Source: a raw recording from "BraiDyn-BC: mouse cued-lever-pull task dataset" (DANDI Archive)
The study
25 water-restricted, head-fixed mice were trained over 15 sessions to pull a lever with the right forelimb within 1 s of a tone and hold it for a water drop, while the dorsal cortex was imaged. The collection was made to relate cortex-wide activity to movement and to behavioural change during learning.

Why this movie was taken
It is one of many routine recordings, not chosen for its content. Female VGluT1-Cre::Ai162 mouse, 195 days old, awake, training day 3 (52 of 70 trials rewarded). GCaMP6s in excitatory neurons reports population calcium, through intact skull. Olfactory bulbs top, visual cortex bottom, left hemisphere left. Left panel: blue-excited fluorescence. Right panel: blue minus violet dF/F, against each pixel's 25th percentile in this clip, -6.3% (black) to +34.9% (white); some blood-flow signal remains on vessels. Clip 0-59.4 s, 199 frames, about 0.3 s apart, each averaging 9 raw frames, so faster events are blurred. Scale not recorded. Tones: 3.9 s (pull too short, no water), 13.3 and 49.0 s (successful). Water: 13.8 and 49.2 s. Lever pulling and licking also occur in bouts outside these trials, including 21-45 s and 57-59 s.

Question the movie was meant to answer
Where and when does cortical activity change, if at all, around tones, pulls, licks, water and body movement?

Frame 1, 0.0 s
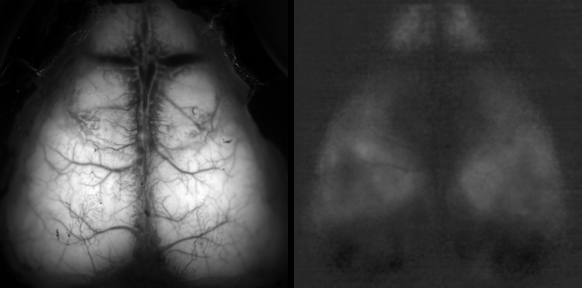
The dorsal cortex of an awake mouse is filmed through intact skull, from the olfactory bulbs, through frontal motor and central somatosensory cortex, to visual cortex, with retrosplenial cortex along the posterior midline. Excitatory neurons carry GCaMP6s. When they spike, voltage-gated channels admit calcium and the sensor brightens, then decays, with a half-decay of about 0.4-0.7 s in cortical neurons of GCaMP6s transgenic mice (PMC4177405). Each patch reports summed activity of many cell bodies and processes, weighted toward superficial layers. Normally motor and somatosensory areas exchange signals through thalamus and long-range cortical axons, and callosal fibres help couple the hemispheres. The task tests how a tone, a right-forelimb pull (controlled mainly by left motor cortex), licking and water recruit this network in a mouse still learning.

The clip opens on the end of a lever pull, which the lever sensor registers at 0.0 s only. Both central somatosensory territories, probably including limb and trunk fields, stand about 7-10% above their low reference level, and the lateral margins and both olfactory bulbs are modestly raised. Medial frontal cortex is near reference, and patches of visual cortex fall slightly below it. Limb and body feedback from the pull could drive the somatosensory pair, and its near-symmetry argues for more than the right forelimb. The dark line crossing the left somatosensory cortex follows a vessel, so it reflects blood rather than neurons.

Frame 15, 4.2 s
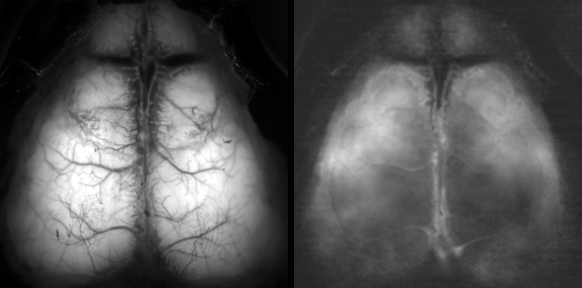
Before the first tone the cortex fluctuates strongly. The paired somatosensory activity fades by 1.5 s, then visual cortex rises mainly on the right, reaching about 17% at 2.1 s, and falls again by 2.4-2.7 s. Medial frontal and retrosplenial cortex rise along with it and linger while somatosensory cortex sits well below reference. No tone, pull or lick is registered then, so this is probably spontaneous or arousal-linked network activity.

Frontal motor cortex recruits on both sides from 3.3 s, the moment the lick sensor first registers contact, and is well up by 3.6 s. The 3.9 s tone therefore cannot have started it; licking already under way is the better explanation. By 4.2 s the rise is stronger and extends into lateral sensorimotor cortex, with the left side ahead (about 25% against 18% in the forelimb fields). The lever registers a pull only from 4.6 s, so the left lead fits the approach to a right-forelimb pull, although orofacial movement probably supplies the bilateral part. The olfactory bulbs recover too, perhaps with sniffing.

The sagittal sinus and its veins lighten from 3.3 s, as licking starts. Blood in these vessels, or a shift of the brain in depth, is likelier than neuronal calcium, because vessels hold their position sideways.

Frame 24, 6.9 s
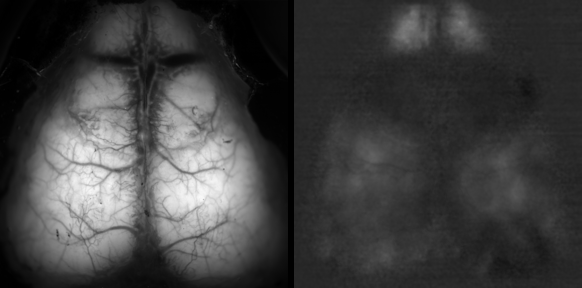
As the short, unrewarded pull is made, cortical activity shifts from frontal motor to central somatosensory cortex, then subsides. The lever moves from 4.6 to 6.1 s and body movement is more than double the session average between 4 and 6 s. Between 4.2 and 5.1 s the probable limb and trunk territories strengthen on both sides, from about 5-8% to 14%. The right forelimb field catches up with the left, so the left lead is brief and the later phase is not specific to the right forelimb. Whole-body feedback through thalamus could drive this, with callosal coupling possibly helping.

Frontal cortex declines first, as licking stops at 4.9 s, and nears reference by 6.0 s, while somatosensory signal lingers until 6.9 s. GCaMP6s decay stretches both tails, but the differing times suggest that somatosensory spiking outlasted frontal spiking. A left visual patch stays modestly raised from 6.0 to 6.6 s and fades by 6.9 s.

The olfactory bulbs keep climbing and reach about 12% at 6.0-6.6 s as the cortex quiets, some 3 s after licking began, so they follow a slower time course, perhaps sniffing. The sinus signal falls sharply between 4.8 and 5.4 s, near the end of licking; it does not look like neuronal calcium.

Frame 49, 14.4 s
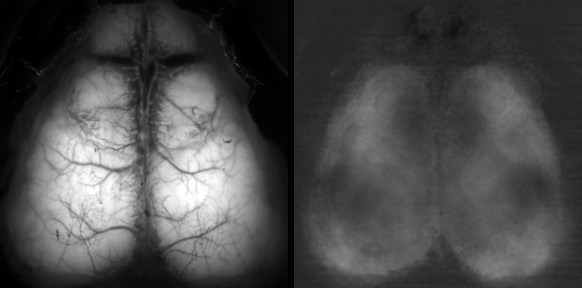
The cortex passes from an uncued movement response through a deep quiet phase into a broad response around the first rewarded trial. The mouse licks at 8.1-8.5 s and pulls the lever at 8.1-9.7 s without any tone. Central somatosensory territories rise to about 12% on both sides and visual cortex to about 20% by 9.0-9.3 s, while frontal cortex rises less. The sinus lightens as the pull starts. Somatosensory activity collapses by 10.8 s, soon after the pull, while visual and neighbouring posterior cortex remain active; the olfactory bulbs peak only then.

From 12.3 to 13.2 s central somatosensory cortex lies well below reference on both sides, as the mouse neither pulls nor licks. Reduced excitatory drive is likely, with blood-flow signal deepening the dip.

The 13.3 s tone leaves the pattern unchanged at 13.5 s, with no visible recruitment. Activity starts at 13.8 s, with the pull and the water, and licking follows at 13.9 s. By 14.4 s excitatory populations are active across both hemispheres, most clearly in lateral frontal, sensorimotor and visual cortex, with little left bias. In this trial, movement and reward recruit the dorsal cortex, and the tone alone does not. The olfactory bulbs drop to about reference instead, out of step with the cortex.

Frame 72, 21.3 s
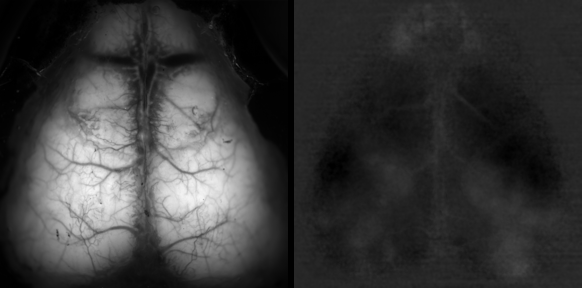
After the reward, the cortex narrows from a global response to a sustained somatosensory one, then switches off. The mouse keeps pulling until 19.9 s and licking until 19.1 s. At 15.6 s excitatory populations remain active almost everywhere, consistent with licking and arousal after the 13.8 s water. By 16.8 s visual and retrosplenial cortex have dropped to near reference while central somatosensory cortex strengthens, at first more on the right. That side bias argues against right-forelimb feedback alone; posture or orofacial contact may be driving thalamic input. A second rise peaks at 18.3-18.6 s, with about 16% in both forelimb fields and a smaller frontal part. Frontal cortex falls away first as licking ends, while both somatosensory territories stay active through 20.1 s, with the pull.

By 21.3 s, with lever and lick sensors silent, lateral frontal and somatosensory cortex lie well below reference, leaving only weak medial somatosensory and posterior activity. Loss of movement drive fits, and a second or so of GCaMP6s decay is enough for this fall.

The olfactory bulbs peak at about 15.9 and 20.4 s, each about 2 s after a cortical rise, so their drive lags the cortex instead of opposing it.

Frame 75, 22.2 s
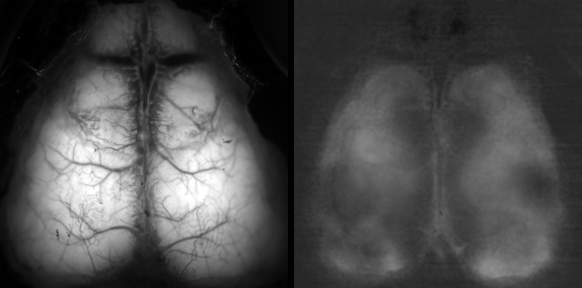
The cortex leaves its quiet state within about 0.6 s, as the lever is pulled again from 21.4 s and licking resumes at 21.7 s. The sagittal sinus and its tributary veins lighten first, at 21.6 s, just after the pull starts and while most of the cortex is still dim, then fade by 22.2 s as cortical signal climbs. This probably marks body movement changing venous blood or brain depth; because GCaMP6s rises slowly, the order does not show that movement preceded spiking.

From 21.9 s excitatory populations recruit in frontal, sensorimotor and posterior visual cortex on both sides, suggesting shared motor and arousal drive. By 22.2 s a focal left sensorimotor patch, probably including forelimb cortex, stands out, consistent with the right-forelimb pull, although the right forelimb field is nearly as active (about 12% against 14%). Visual activity is stronger on the right, while medial frontal and retrosplenial cortex stay low and a right lateral patch, probably whisker cortex, lags. The olfactory bulbs drop to about reference, as in the broad response at 14.4 s, perhaps from altered sniffing.

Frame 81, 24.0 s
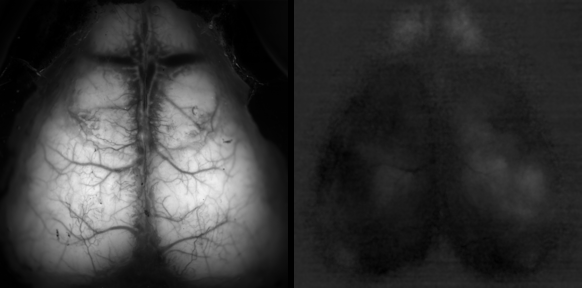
The broad recruitment peaks and collapses within about 1.5 s, because the movement itself ends: licking stops at 22.7 s and pulling at 22.8 s, with neither registered again before the end of this interval. By 22.5 s right sensorimotor cortex has matched the left patch at about 18%, so the left lead is again brief and probably gives way to bilateral movement or feedback. The sagittal sinus and its veins lighten at that moment and fade by 22.8 s, consistent with another body movement.

Visual and retrosplenial cortex fade first, followed by frontal cortex, while somatosensory populations hold on until about 23.4 s. By 24.0 s most of the cortex is near or below reference. Spiking has probably dropped once motor drive and limb feedback are lost. The main survivor is right somatosensory cortex, including the lateral patch that lagged at 22.2 s, though only near reference level. It may be whisker cortex receiving later left-sided touch, which right-forelimb feedback would not explain.

The olfactory bulbs climb from 22.5 to 23.7 s as cortex falls, again trailing the cortical rise, perhaps with renewed sniffing.

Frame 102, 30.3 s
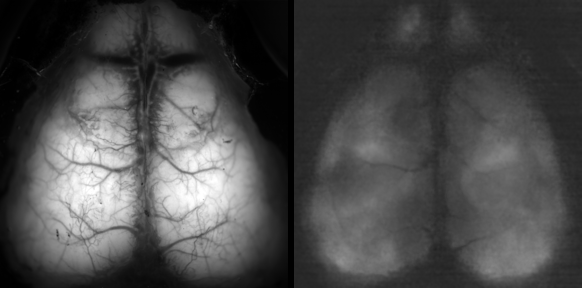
The cortex runs through two recruitment cycles, each tied to its own short episode of movement. Between them, and before the first, neither lever nor lick sensor is active and the cortex is quiet. At 25.2 s only the right lateral patch lingers. The mouse licks at 25.3-26.4 s and pulls at 25.7-26.5 s; frontal and lateral sensorimotor populations rise from 25.5 s and are active on both sides by 26.1 s, more on the left in sensorimotor cortex. Medial frontal and visual cortex stay low. By 27.0 s frontal signal has fallen and visual cortex has risen, mainly on the right, after the pull is over, so it may reflect arousal or vision more than the movement. By 28.2 s somatosensory cortex is below reference.

The second cycle begins at 29.1 s, just after pulling and licking resume at 28.9 s. It is frontolateral by 29.4 s and nearly cortex-wide by 30.3 s, with paired central sensorimotor patches and strong visual activity. Frontal signal has already weakened by then, as licking ended at 29.8 s while the pull continued to 30.5 s. This suggests that frontal cortex follows licking more than lever holding.

The olfactory bulbs fall below reference by 28.5-28.8 s, before the sinus lightens at 29.1 s, and rise again by 30.3 s. That order argues against a shared displacement, so altered sniffing remains possible.

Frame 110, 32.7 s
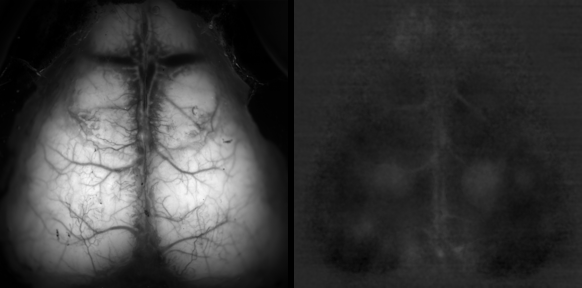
The second recruitment cycle closes from front to back after the pull ends at 30.5 s. Visual cortex peaks at 30.6 s, strongest on its left posterolateral side at about 20%. By 31.2-31.5 s lateral frontal populations have fallen to reference, while somatosensory and posterior cortex stay active until 31.8 s. Sensory feedback or arousal probably outlasts the motor drive, although much of the late visual excess comes from the blood-flow correction, as expected if vessels there have dilated.

Between 31.8 and 32.4 s most of the cortex drops to or just below reference, leaving faint right lateral and medial visual patches. Spiking probably fell. The olfactory bulbs, bright since 30.9 s, collapse from about 19% to 3% in the same 0.6 s. The fall is quick but close to what GCaMP6s decay in transgenic cortex allows (PMC4177405), and vessels keep their position, so displacement is not needed to explain it; a sniffing burst may have ended.

At 32.7 s paired central somatosensory patches, probably limb or trunk, show faintly while frontal cortex stays low. No pull or lick is registered then. If this starts a new cycle, it does not begin anteriorly like the last two.

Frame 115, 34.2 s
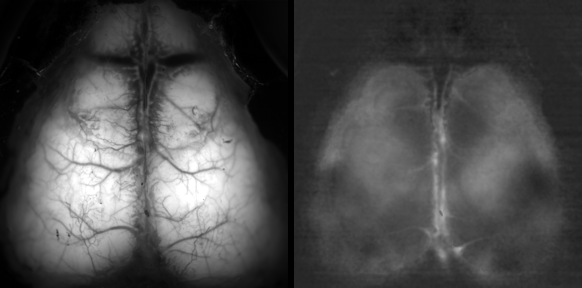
The cortex starts a third recruitment cycle, and it begins in medial frontal cortex, the region that lagged or stayed low earlier. The paired somatosensory patches fade by 33.0 s, so they were a brief event and not the start of this cycle. While lateral and visual cortex lie below reference, medial frontal populations stand out faintly at reference level at 33.0 s and rise above it on both sides by 33.3 s, along with weak posterolateral patches. Lever and lick sensors register movement only from 33.6 s, so this may be secondary motor cortex engaging before a movement, though the imaging alone cannot show intent.

From 33.6 to 34.2 s, as pulling and licking begin together, activity spreads into lateral frontal and central somatosensory cortex on both sides, strongest in right somatosensory cortex, while medial frontal cortex falls behind. Licking and bilateral limb or body feedback fit better than the right forelimb alone. Visual cortex is only weakly recruited so far.

The sinus starts to lighten at 33.3 s and stays bright through 34.2 s, longer than in earlier flashes, suggesting a sustained venous change with movement that may begin slightly before the lever sensor registers it. The olfactory bulbs are dark as it begins.

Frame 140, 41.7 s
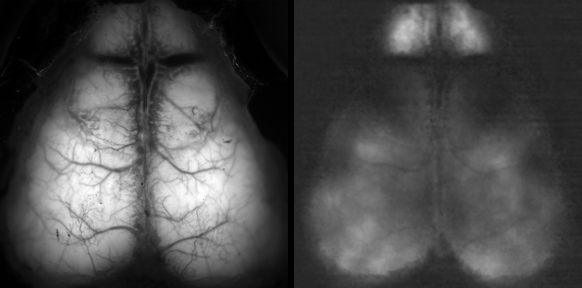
Cortical activity completes the third recruitment cycle and runs a fourth, both moving from frontal to somatosensory cortex. Lateral frontal populations peak at 35.1 s, at about 20% on both sides, coinciding with a single registered lick during a long lever pull (33.6-37.0 s); the medial frontal cortex that began this cycle stays low. Orofacial drive is plausible. By 36.6 s activity has moved to somatosensory and visual cortex, while the lever is still pulled without licking and body movement reaches its highest level of the clip, so limb and body feedback fits. By 37.8 s mainly right somatosensory cortex persists, with visual cortex, and frontal cortex is at or below reference.

Lateral frontal cortex recruits again at 39.0-39.6 s, more weakly, while the mouse licks (38.8-39.6 s), then falls although pulling continues to 41.6 s. A compact left sensorimotor patch, probably forelimb cortex, is clear by 40.5 s and persists at 41.7 s. Its right counterpart is broader and at first brighter, so the activity is bilateral and not a simple sign of the right-forelimb pull. Visual cortex strengthens meanwhile.

The olfactory bulbs peak late in each pull, near 17% at 36.9 s and 23% at 41.7 s, about 3 s after each onset. Because the sinus is also bright at 36.6 and 40.5 s, the two are not simply opposed; sniffing after licking is possible.

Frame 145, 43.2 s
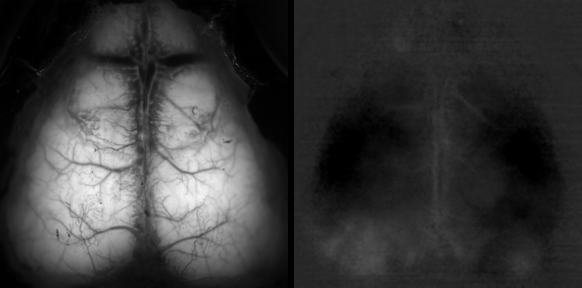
The fourth cycle shuts down from front to back, leaving the cortex in another quiet trough because the mouse has stopped moving. The lever pull ended at 41.6 s, no lick is registered, and body movement averages only about a third of the session level between 42 and 44 s. The left sensorimotor patch, probably forelimb cortex, and its right counterpart fade by 42.3 s, within a second of the lever's release, as limb feedback ceasing would predict. Visual populations hold on until about 42.6 s, then decline to a weak remnant, mainly on the left, by 43.2 s. Arousal or visual drive may outlast the movement signal, as in earlier cycles.

Lateral sensorimotor cortex, probably including whisker and orofacial fields, keeps sinking below reference on both sides from 42.3 to 43.2 s. Reduced excitatory spiking is likely during the pause, while blood-flow signal adds a smaller part.

The olfactory bulbs, at their peak when the pull ended, fade over about 1.2 s and are near reference by 42.9 s, while frontal cortex stays low; reduced sniffing is one possibility.

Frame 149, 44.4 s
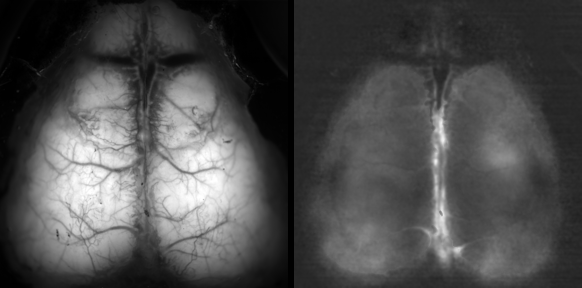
The cortex leaves the trough and starts a fifth recruitment cycle, again from the front, with no tone or water nearby. The lateral sensorimotor dips shrink by 43.5 s, then frontal motor populations on both sides activate abruptly by 43.8 s, to about 10-13%, along with the right lateral margin. Central cortex is still low. The lick sensor registers contact only from 44.2 s and the lever from 44.4 s, so this fits preparation or the first, undetected part of a bilateral orofacial movement.

By 44.1 s the frontal signal has dropped by about a third as the sagittal sinus and its veins lighten. Such a fall is within reach of GCaMP6s decay, so the frontal activation was probably a short volley. The venous change follows frontal recruitment here, whereas at 21.6 s it led, and it comes as licking starts, consistent with motor activity preceding the movement.

By 44.4 s modest activity spans both hemispheres, with visual cortex strongest on the left and a focal right somatosensory patch of about 16%. Left-sided limb, posture or whisker feedback would fit this patch better than the right-forelimb pull. The medial olfactory bulbs are slightly dark from 43.5 s, before the sinus change.

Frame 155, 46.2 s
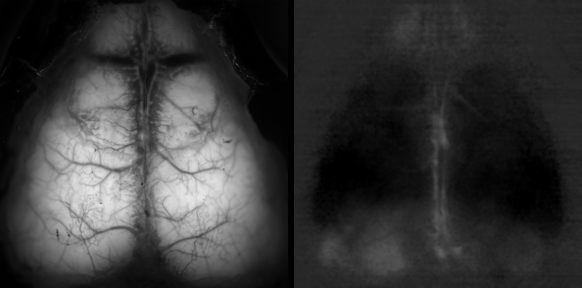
The fifth cycle spreads from its right somatosensory focus to both hemispheres, then collapses as licking ends at 44.9 s and pulling at 45.1 s. The right patch strengthens to about 20% at 45.0 s, against 14% on the left, and lateral sensorimotor and visual cortex are active on both sides by then. Left-sided touch or postural feedback may have led, with arousal or orofacial drive broadening it; during a right-forelimb pull this right-sided lead shows that the side of the focus is not fixed by the lever. Medial frontal cortex stays lower.

Between 45.3 and 46.2 s frontal and somatosensory populations fall well below reference. Loss of movement drive fits, as the episode is over and earlier cycles also ended with theirs. The dip is at least as deep before blood-flow correction, so residual blood signal is not needed to explain it; reduced spiking is the simpler reading. The sinus dims over the same period.

Visual cortex outlasts the rest, mainly on the right at 45.9 s; by 46.2 s only weak left patches remain as the right fades. Sensor decay and some continued visual drive cannot be separated at this level. The olfactory bulbs rise at 45.3-45.9 s, as movement ends, then weaken by 46.2 s, perhaps with a sniffing burst.

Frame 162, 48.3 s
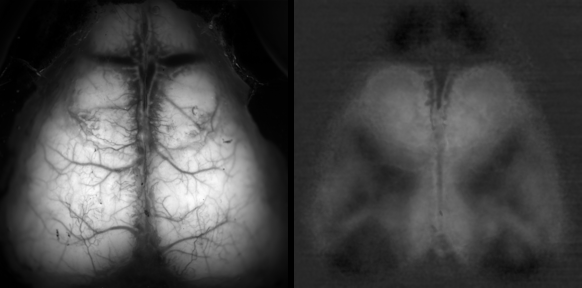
After the pulling and licking bout, the cortex switches to a midline-centred state unlike the movement-linked cycles. Somatosensory populations stay deeply below reference on both sides through 46.8 s, while visual activity evens out between the hemispheres. By 47.4 s medial frontal and retrosplenial cortex recruit together, with visual cortex and the lateral margins, and the midline pair strengthens to about 10-14% by 47.7 s. A weaker version of this pattern appeared at 2.4-2.7 s, also between movements. Cingulate and retrosplenial cortex are functionally coupled in awake resting rats (PMC3220684). Lever and lick sensors are silent and body movement is under half the session average, so internally generated activity during stillness is plausible.

Activity weakens at 48.0 s and visual cortex drops below reference, but retrosplenial signal persists. Frontal motor cortex then rises broadly and symmetrically by 48.3 s, strongest medially. This is about 0.7 s before the tone and before any registered lick or pull, so the tone cannot be its cause; spontaneous drive or movement preparation might be. The blood-flow reference hardly changes through the dip and rebound, which supports a neuronal origin. The olfactory bulbs are dark from 47.1 s, perhaps with altered sniffing.

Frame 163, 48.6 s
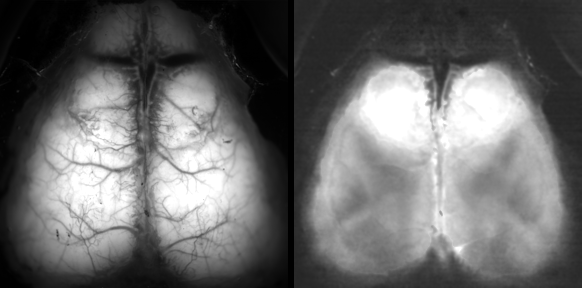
Frontal motor cortex on both sides fires a strong, synchronized burst just before the 49.0 s tone, so the tone cannot have started it. Within 0.3 s the frontal signal climbs from about 10% to 30-34%, the top of the scale, well above the 15-20% of earlier frontal peaks, over a larger area on the left. The modest rise at 48.3 s was therefore the start of real recruitment.

The lick sensor first registers contact at 48.7 s, within this sample, so licking or preparation for it may share in the burst. But movement may not be required: in other recordings of this same mouse, similar bilateral frontal bursts occur with no lick or pull registered, some while the body is almost still. A spontaneous, unusually synchronous discharge is therefore a real alternative. The near-symmetry also argues against the right forelimb as the main driver.

The rise is cortex-wide. Retrosplenial cortex reaches about 24%, next to frontal cortex and still above its neighbours, so the frontal burst builds on the midline-centred state. Somatosensory and visual cortex climb from about reference to 15-23%, with central somatosensory fields lagging. The sinus and a right posterior vein lighten too, but the blood-flow reference changes by only a few percent over the cortex, so most of the rise is probably calcium. The olfactory bulbs recover only to about reference.

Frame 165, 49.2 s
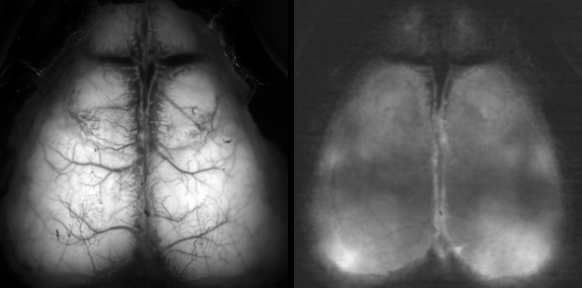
The frontal burst collapses while visual cortex takes over as the rewarded trial unfolds. Medial frontal signal falls from the top of the scale to about 20% at 48.9 s and 11-13% at 49.2 s, giving a burst only about 0.7 s wide at half height, where earlier frontal rises lasted 1.5 s or more. It halves in about 0.4 s, which GCaMP6s in transgenic cortex can do (PMC4177405), so a single brief volley explains it without displacement or blood. Its shape differs from the movement-linked rises and matches bursts seen in this mouse at rest. Large, brief, bilateral frontal events occur as epileptiform discharges in some other GCaMP6 lines (PMC5604087), so that possibility deserves an electrical recording; the imaging cannot decide it.

Visual cortex brightens on both sides to about 25%, as a compact posterolateral focus on the left and a broader area on the right. Because it rises against the general dimming and is already up by 48.9 s, arousal or movement fits better than the tone alone. The lever pull registers at 49.1 s, 0.1 s after the tone and during licking, so the mouse was probably already moving.

Small lateral sensorimotor patches appear on both sides at 49.2 s, perhaps orofacial or whisker fields, while central somatosensory cortex stays weakest. No left forelimb focus stands out yet. The olfactory bulbs begin to recover, possibly with sniffing.

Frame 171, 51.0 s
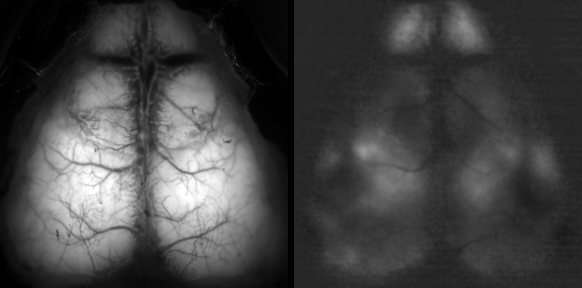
After the reward, the cortex narrows from broad recruitment to focal somatosensory activity while the mouse keeps pulling and licking. Visual populations peak around 49.2-49.5 s, then fade by 50.4 s, while medial frontal cortex falls before lateral frontal cortex, where licking drive may linger. A left sensorimotor focus, probably forelimb cortex, emerges by 49.5-49.8 s, about 0.5 s after the lever pull begins, and outlasts the general decline. By 51.0 s it stands at about 14-16%, clearly above its right counterpart at about 9%. Right-forelimb feedback or lever holding fits, although lateral patches on both sides, probably orofacial, suggest licking too.

Just behind these patches, lateral cortex, probably whisker fields, drops to or below reference, most deeply on the right. Reduced whisking or local inhibition could lower spiking there, with blood signal possibly adding to the dip. By 51.0 s paired central patches, probably limb or trunk, strengthen afresh, consistent with postural feedback.

The olfactory bulbs brighten between 50.1 and 50.7 s, after the sinus signal has faded and about 2 s after licking began. That repeats their delay in earlier bouts, so a trailing drive such as sniffing is plausible.

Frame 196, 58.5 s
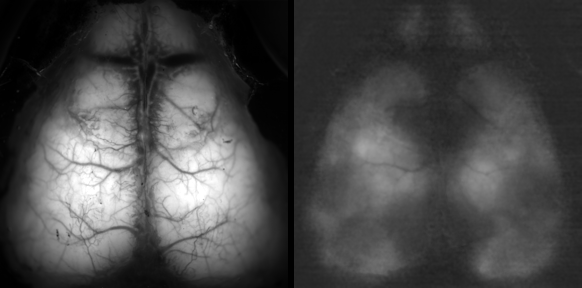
The left somatosensory focus outlives the rewarded trial for as long as the lever is worked, then the cortex recruits broadly again with a new bout. Pulling and licking continue until 54.2 s, and the left focus and paired central patches decline slowly through that time and fade after 54.6 s, with the left forelimb field about 5% above the right. Continued lever holding and posture explain this persistence far better than sensor decay. Visual cortex meanwhile falls, with the left side below reference by 54.6 s; reduced excitatory drive is likely.

By 56.1 s central cortex is quiet, but compact lateral fields on both sides, probably whisker cortex, and visual cortex rise faintly, before any lick or pull, perhaps as whisking resumes.

Licking resumes at 56.9 s and pulling at 57.2 s, and both hemispheres activate at 57.0 s. The left focus returns in the same place as after the rewarded pull, reaching about 21% at 58 s against 12-14% on the right, strengthening its reading as right-forelimb cortex. Visual cortex is at first brightest on the right. Central patches peak on both sides at 58.2 s, suggesting later bilateral limb or postural feedback, while medial frontal cortex stays low. The olfactory bulbs stay dark until 57.6 s and rise only at 57.9-58.2 s, trailing the cortex again.

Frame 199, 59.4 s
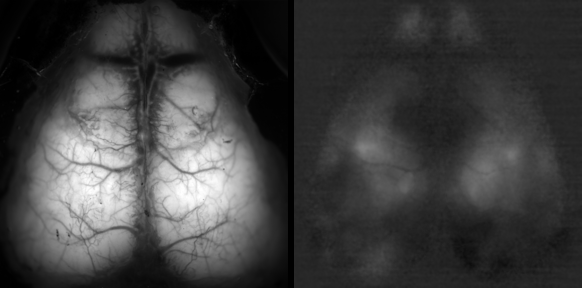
The cortex narrows from broad recruitment to paired somatosensory activity as the last pulling and licking bout ends at 59.2 s. Frontal populations fade first, largely by 58.8 s, before the bout is over, as frontal signal did in earlier cycles. Visual cortex holds until then and drops by 59.1 s, falling just below reference on the right by 59.4 s while a small left patch lingers. Arousal or visual drive has probably waned.

The left focus, probably right-forelimb cortex, dims but remains distinct, and a smaller spot at the mirror position on the right suggests that both forelimbs are engaged, or that callosal input recruits the mirror site. The paired central patches also persist, and a compact left medial spot stands out by 59.4 s, perhaps hindlimb or trunk cortex receiving postural feedback.

The olfactory bulbs are weakly above reference, about 6% at 58.8 s, as the cortex dims, possibly with sniffing. The clip ends as it began, with a pull just finishing and the paired somatosensory fields as the main active cortex.

